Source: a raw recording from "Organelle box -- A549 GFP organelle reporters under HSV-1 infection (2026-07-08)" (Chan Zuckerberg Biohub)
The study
Live A549 human lung adenocarcinoma cells, each well carrying one GFP-tagged organelle marker, are left uninfected or infected with mCherry-tagged herpes simplex virus 1 (HSV-1) at MOI 3 and imaged on a spinning-disk confocal.

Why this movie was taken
It is one field of many (well B3, infected), collected to follow organelles, cell shape, nuclei and virus signal together; it was not chosen for what it shows. For this marker there are 32 infected and 18 uninfected fields. Top left: GFP-TOMM70, mitochondrial outer membrane, a maximum projection that may not span the cells' whole depth. Top right: label-free phase, reconstructed from brightfield, one plane. Bottom left: the virus's mCherry, which fills infected cells, one plane. Bottom right: Hoechst (DNA), one plane. Seven frames, at 0, 3, 6, 9, 12, 15 and 18 h after virus was added; 0.351 µm per pixel. Cells can move, divide or detach unseen between frames. Fluorescence is shown with gamma 0.7 and fixed contrast, and the brightest parts can saturate; bleaching, drift and focus are not corrected.

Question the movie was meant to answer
Over 18 h after virus is added, what, if anything, changes in the mitochondrial marker, cell shape, virus signal and nuclei, when, and in which cells?

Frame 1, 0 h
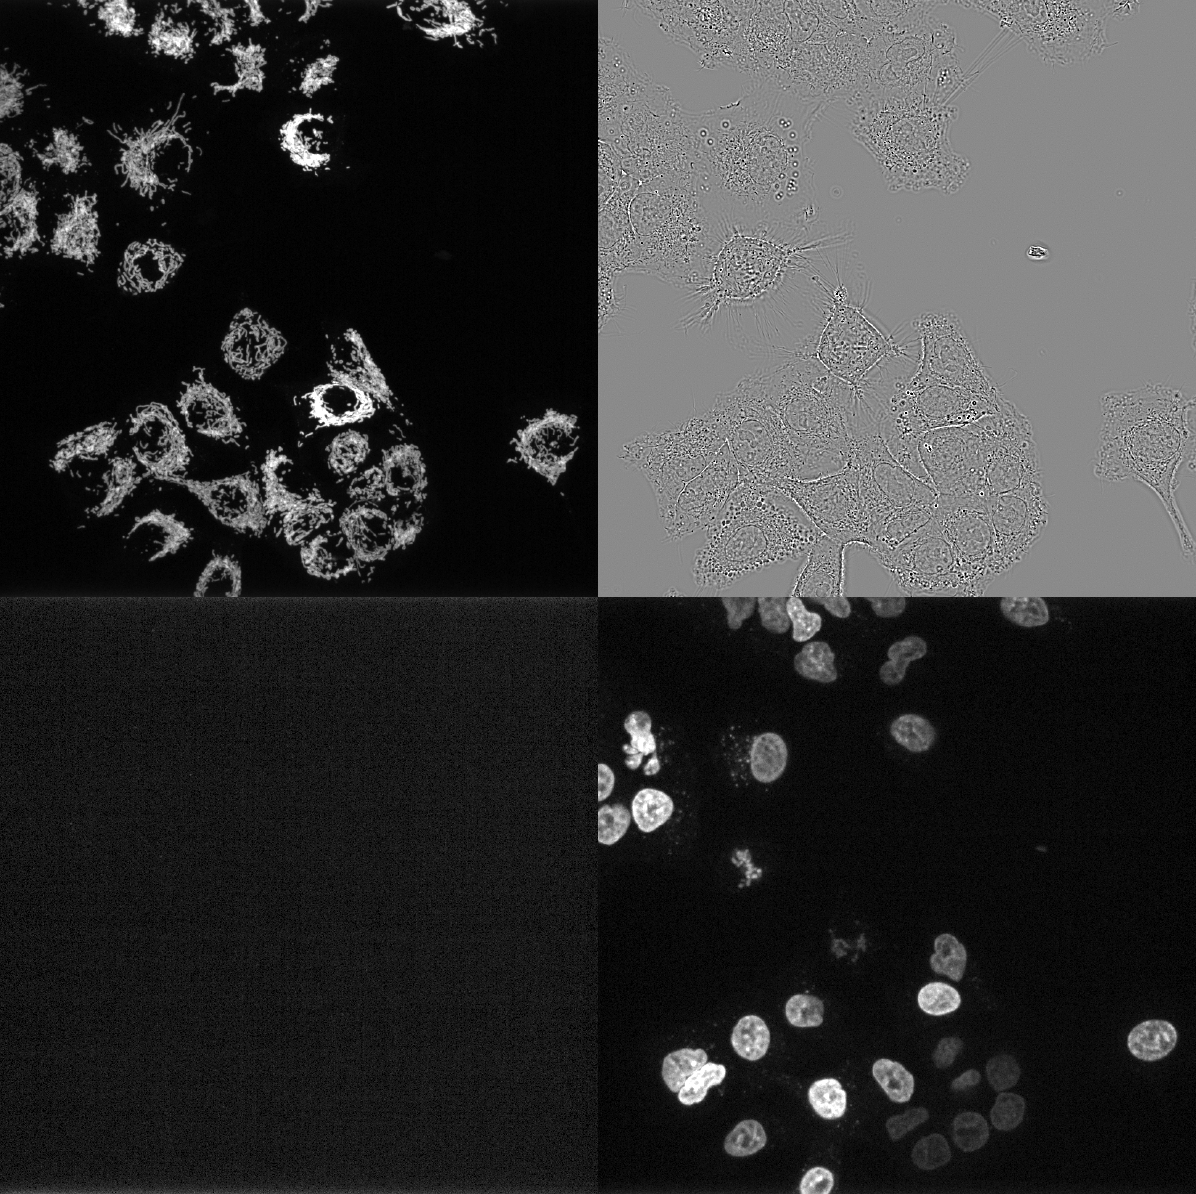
These are A549 lung carcinoma cells, epithelial cells growing as flat islands with a few solitary neighbours. GFP-TOMM70 marks the mitochondrial outer membrane, where TOMM70 helps import proteins and acts in antiviral signalling through MAVS. Mitochondria normally fuse, divide and travel along microtubules, so their layout reports both cell health and cytoskeletal order. In other work, HSV-1 enters, sends its capsid along microtubules to the nucleus, and transcribes and replicates its DNA there, displacing host chromatin and remodelling the cytoplasm. The experiment asks when these effects appear, and in which cells.

At 0 h the cells look uninfected. No cell shows mCherry above background, as expected before viral genes are expressed, though this cannot tell us which cells have already bound virus. Most mitochondria form threads around the nucleus, some reaching outward, and two cells carry much more GFP-TOMM70, probably from uneven reporter expression. The population is cycling: two neighbouring cells are in mitosis, with condensed chromosomes, no nuclear outline, contracted bodies held by retraction fibres, and mitochondria kept around the chromosomes. Interphase nuclei are mostly smooth ovals with textured chromatin. One lobed, fragmented nucleus predates any viral effect. Hoechst is dim in one tight cluster, probably from poorer dye uptake, stronger efflux or focal depth.

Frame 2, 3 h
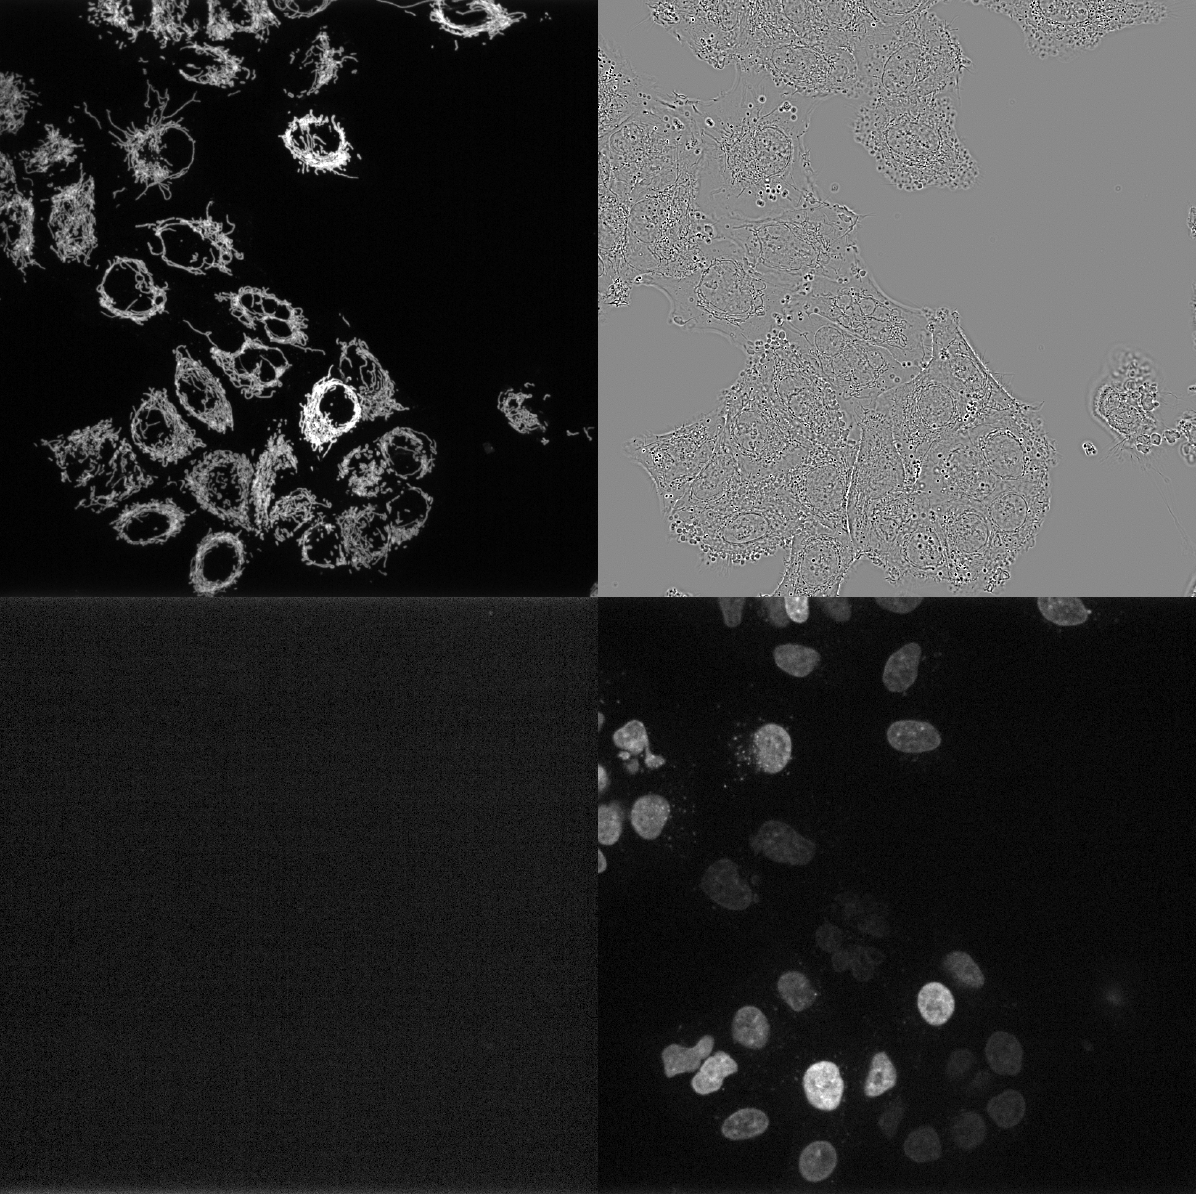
Cell division finishes while infection stays silent. Where each mitotic cell stood there are now two flattened interphase cells, almost certainly its daughters, and the retraction fibres are gone, so these cells completed mitosis and respread within 3 h. One pair has broad, faint nuclei. The other has petal-shaped, lobed nuclei with mitochondria threaded between the lobes, probably from imperfect chromosome segregation or nuclear reassembly, since viral expression is not detectable.

mCherry remains at background in every cell. Entry and immediate-early transcription may already be under way, but the reporter has not accumulated enough to show it.

Mitochondria are longer in many cells, especially the new daughters, consistent with fusion after mitosis and with cell spreading. Two uninfected fields show no such lengthening over the same interval, so early infection or the inoculation itself could contribute, although flatter cells would also make threads easier to resolve. At the isolated position near the edge, the cell is contracted and rough, with sparse mitochondria and a blurred, faint nucleus. If it is the same cell, it is probably rounding out of focus, from stress or loss of adhesion.

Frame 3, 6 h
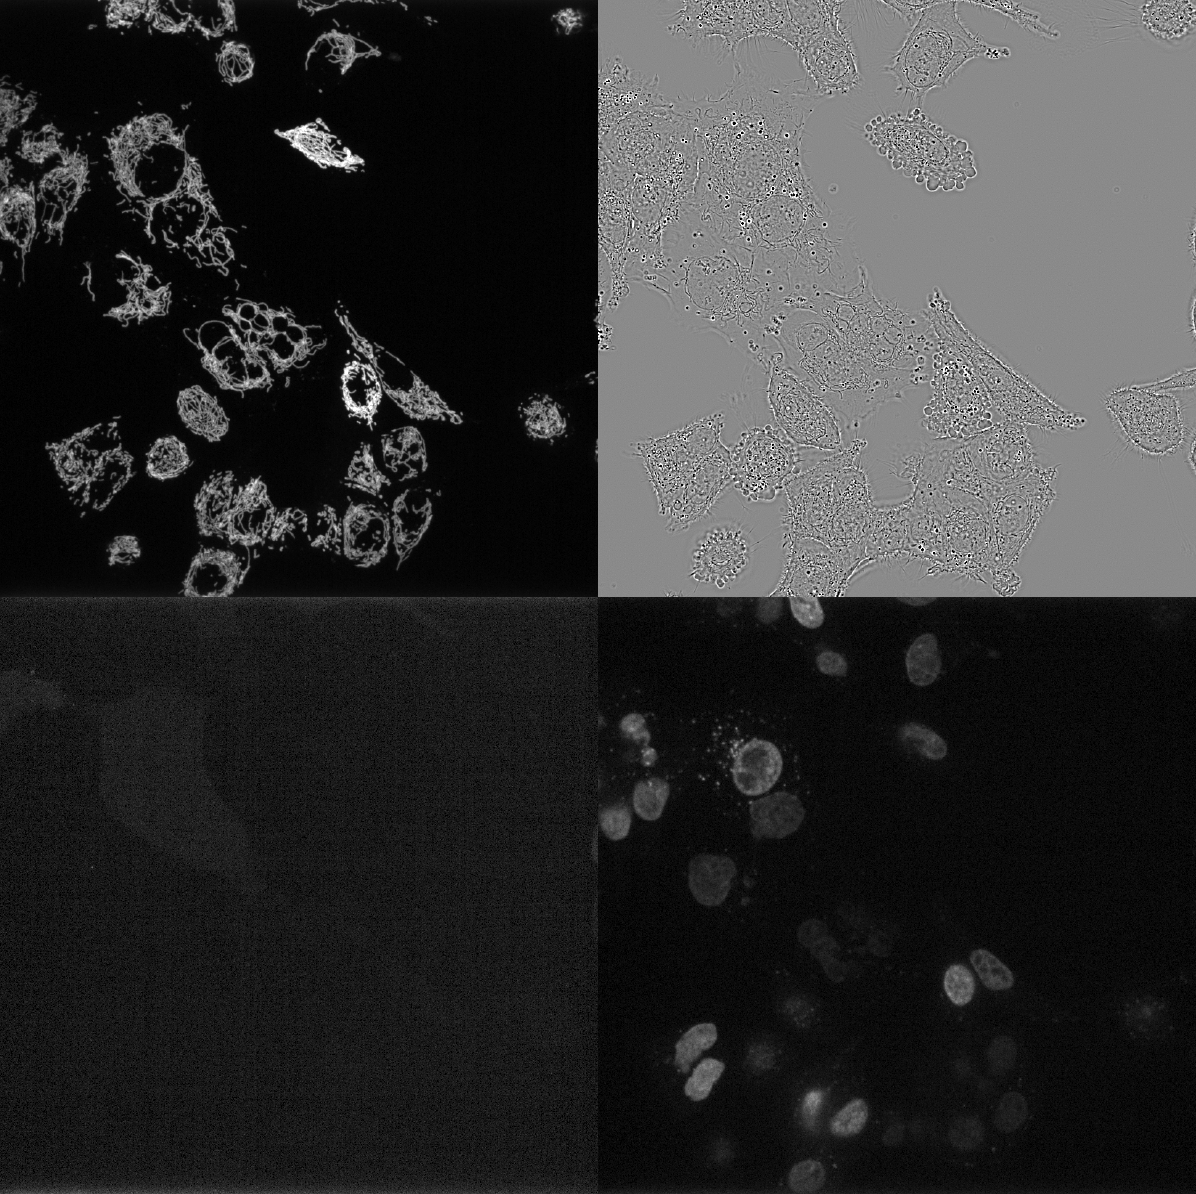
Viral gene expression is now detectable, but in only a few cells. Faint mCherry fills a broad body in the upper-left island, a neighbour at its edge, and cells at the field's upper margin, so their infections are ahead of the rest or express the reporter more strongly. In the broad body the signal is equally bright around two nuclei, a large one and one of the broad, faint daughter nuclei, with no step between them, so these cells may already share cytoplasm. The sister daughter is still near background.

The large nucleus has a Hoechst rim around a darker interior, where it was evenly textured at 3 h. This fits chromatin pushed outward by a growing viral replication compartment, as in other infected cells [PMC6832731], although no viral DNA is labelled. Its mitochondria remain long threads around the nucleus, so early expression has not fragmented them.

Several cells without detectable mCherry have contracted and the lower island has opened gaps, while uninfected fields keep spreading over the same hours, so sub-threshold infection may be weakening adhesion. Their knobbly borders are less telling, because uninfected cells show them too. The isolated cell remains attached with a compact, smoother outline, so progressive detachment now looks less likely.

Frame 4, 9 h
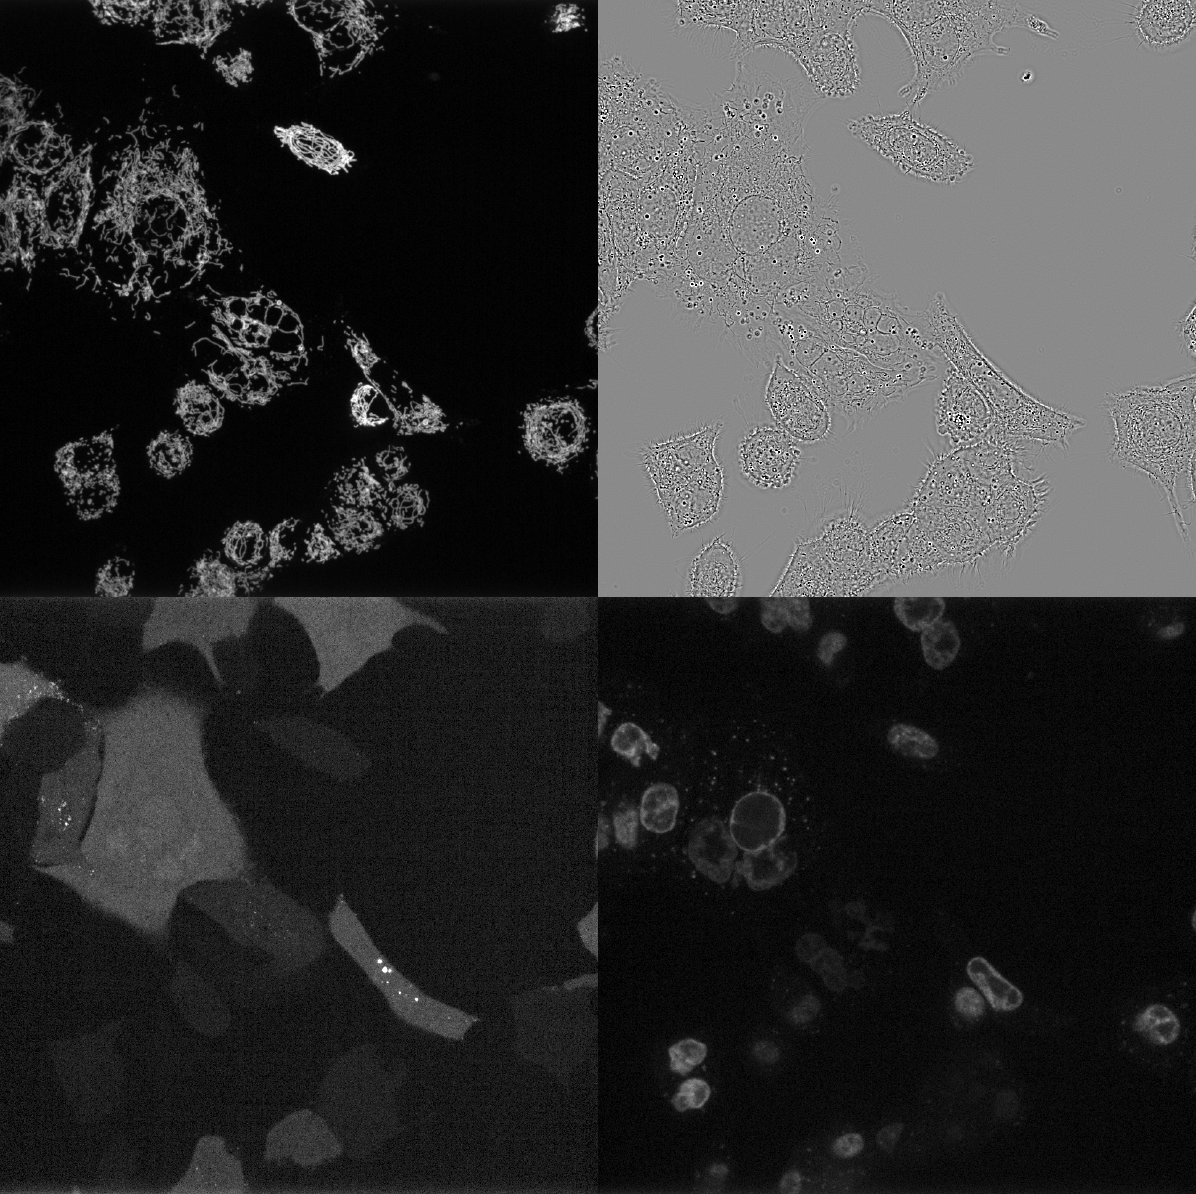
Infection has moved from isolated early expression to widespread viral gene expression: mCherry now fills cells across the field, strongly in the upper islands and the central elongated cell, weakly in many others. Nuclei are reorganising too. In the large early-expressing cell, Hoechst is now a thin rim around a nearly empty interior, and the elongated cell and upper cells show similar rims, fitting expanding replication compartments. Even the faintly expressing lower-left cells have round dark cavities in nuclei that were evenly filled at 6 h.

The second daughter nucleus, separate and near background at 6 h, now lies against the large nucleus and its sister within one evenly mCherry-filled body, and its mitochondria have joined a broad shared array. Virus-driven cell fusion is likely, though overlapping cells could mimic it.

Mitochondrial responses differ: the fused-looking body keeps many threads, the elongated cell's are clumped toward its ends, and mitochondria in the lower-left cells and lower island are short fragments. Fragmentation therefore does not simply track mCherry level.

The knobbly upper cell has smoothed and the isolated right-hand cell has spread further, so contraction is partly reversible, but the bright GFP-TOMM70 cell of the lower island and a small round cell are still knobbly.

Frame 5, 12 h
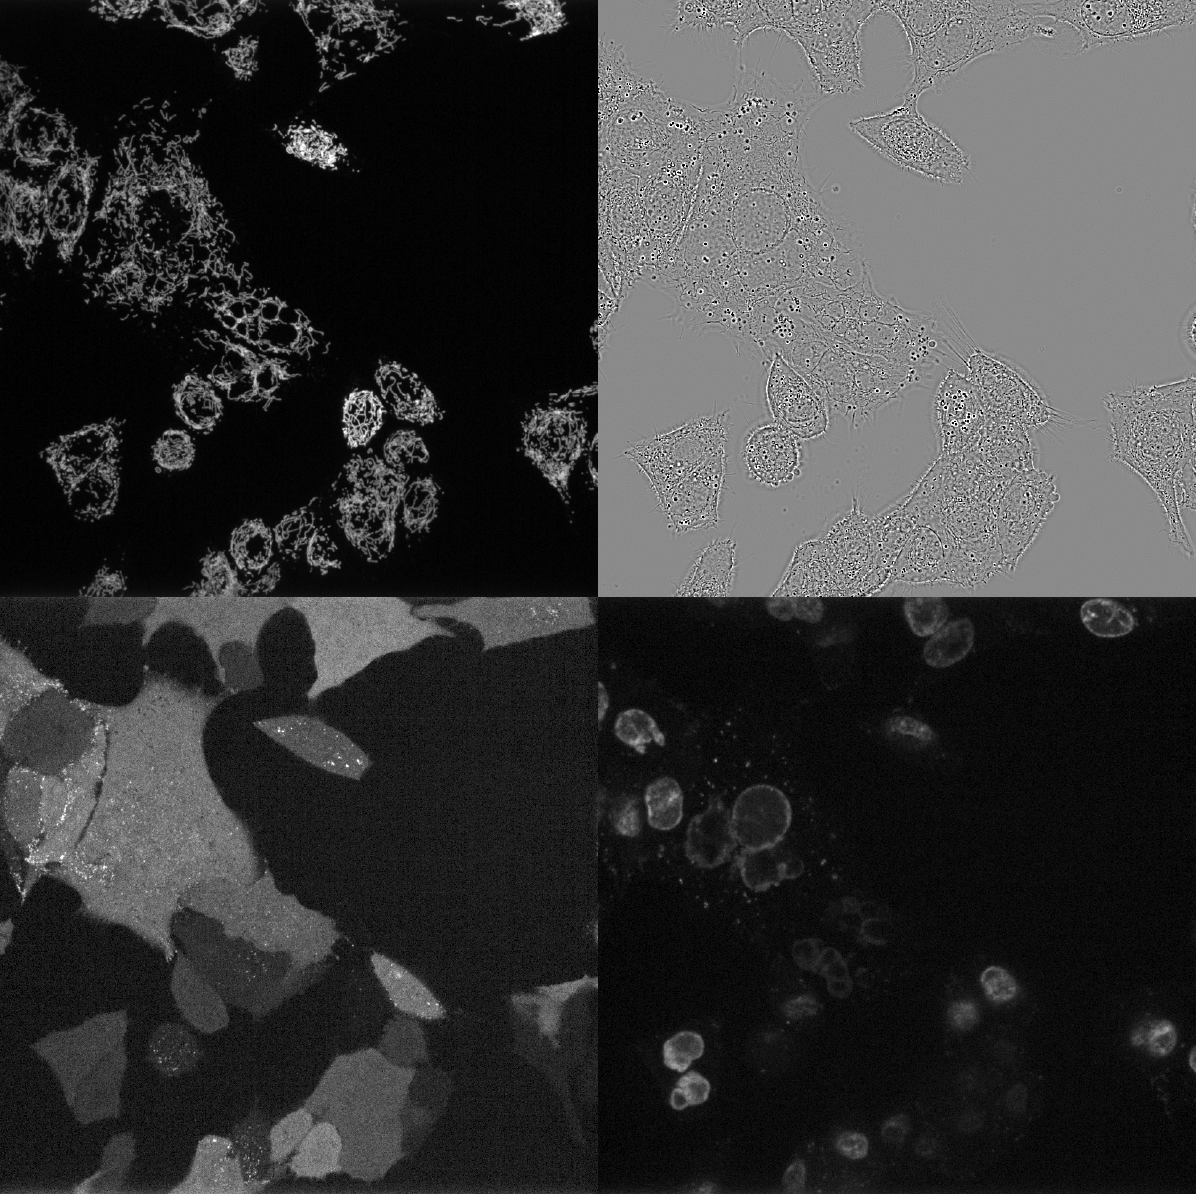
Nearly every cell now expresses viral genes: mCherry has risen across the field, including the lower island and lower-left cells that were faint at 9 h. Lower-left nuclei now show clear rims or crescents around dark interiors despite modest mCherry, and the fused-looking body's smaller nuclei are hollowing too. Sharp intensity steps between neighbours, including a 3.5-fold step between the two petal-nucleus cells, show that these still have separate cytoplasms, so fusion is not general. In the lower island, however, one even mCherry-filled body spans several nuclei whose mitochondria were separate at 6 h, probably a second fusion.

In the spindle-shaped cell with bright GFP-TOMM70, mitochondria collapsed from a cage of long threads into short, crowded pieces as mCherry rose and puncta appeared. That timing suggests an infection effect, though a focal shift could contribute. The lower island's fragments have instead begun to lengthen again.

The elongated central cell has pulled in, leaving fine retraction fibres, and its nucleus has rounded, probably as adhesion or cytoskeletal tension fell. The rounded upper-right cell instead spread flat while expressing mCherry, so infection does not force immediate rounding.

Puncta concentrate along left-island cell contacts. They may be virus or tagged protein gathering there, or endosomal aggregates.

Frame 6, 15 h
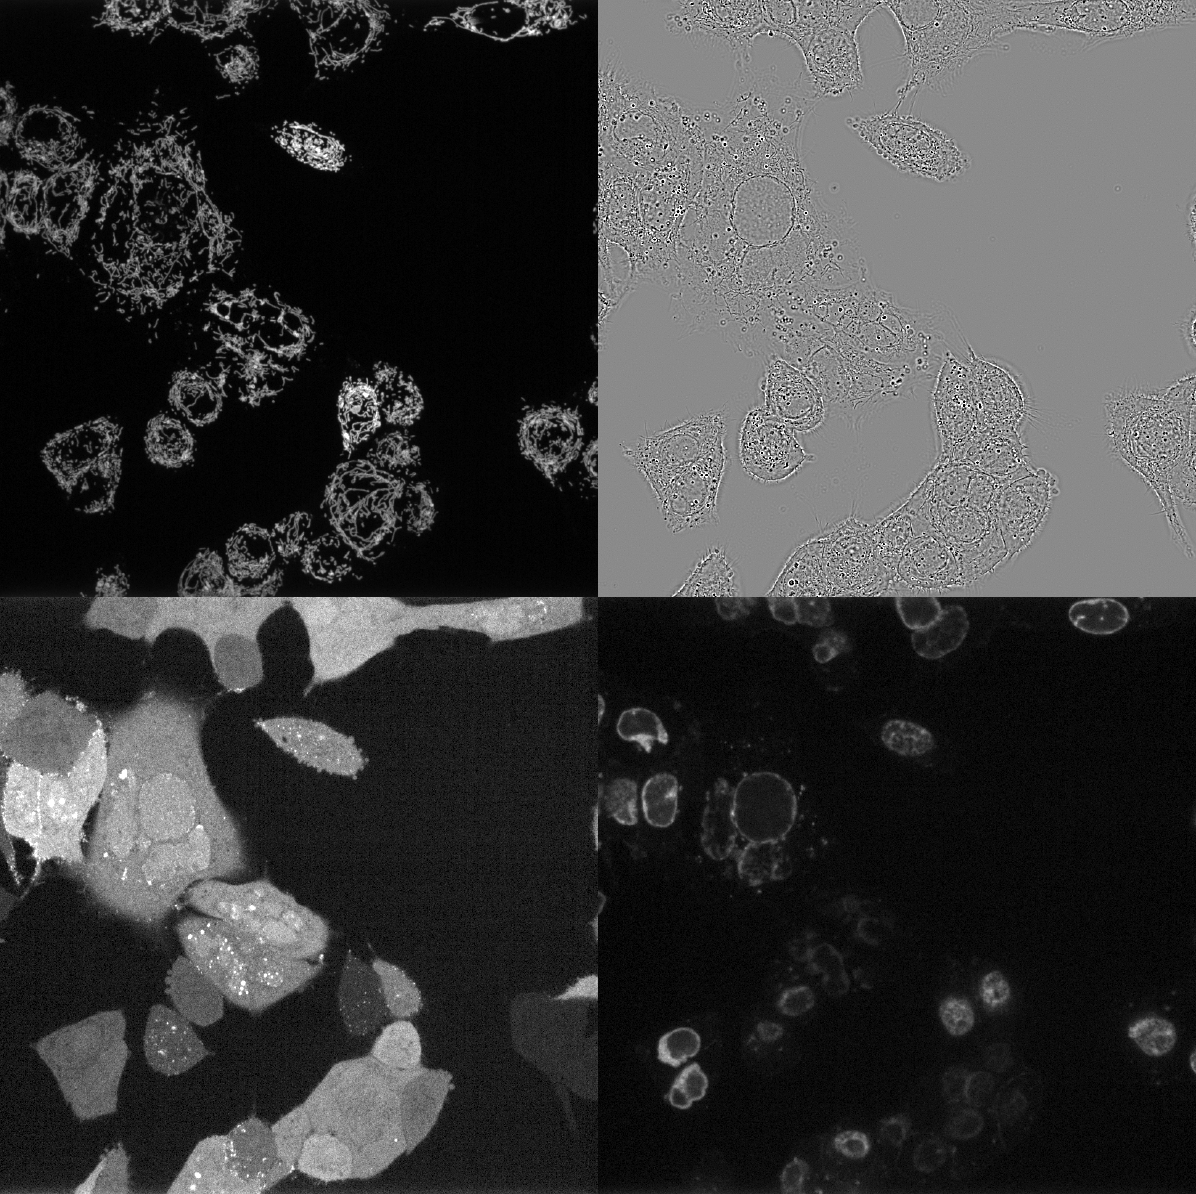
Cytoplasms are probably joining in more places. The petal-nucleus cells now have much stronger mCherry and large puncta, and the dimmer one has risen about sixfold against twofold in its partner, nearly closing the step between them. A cleft cuts in from each side but not across the middle, where signal is continuous, so they have probably begun to fuse. The bright left-island pair has also become equal in mCherry, with only a thin line of puncta between the cells.

Chromatin displacement has deepened: the lower-left nuclei's dark interiors are emptier, and left and upper nuclei have sharper rims, fitting larger replication compartments. The lower-left cells show this despite modest mCherry, so reporter brightness does not rank infection stage. The bright GFP-TOMM70 cell in the lower island shows mCherry for the first time, a late onset. Nuclei in the fused-looking body stand out above its cytoplasm in mCherry; because its margins have blurred, a higher focal plane may explain this.

Mitochondria still diverge: the spindle cell's remain fragmented, while in the multinucleate lower-island body the short pieces have become long, curved cables around three nuclei despite strong mCherry. The spindle cell and the one below the petal pair have knobbly edges, probably from cortical blebbing, whereas the small round cell has respread.

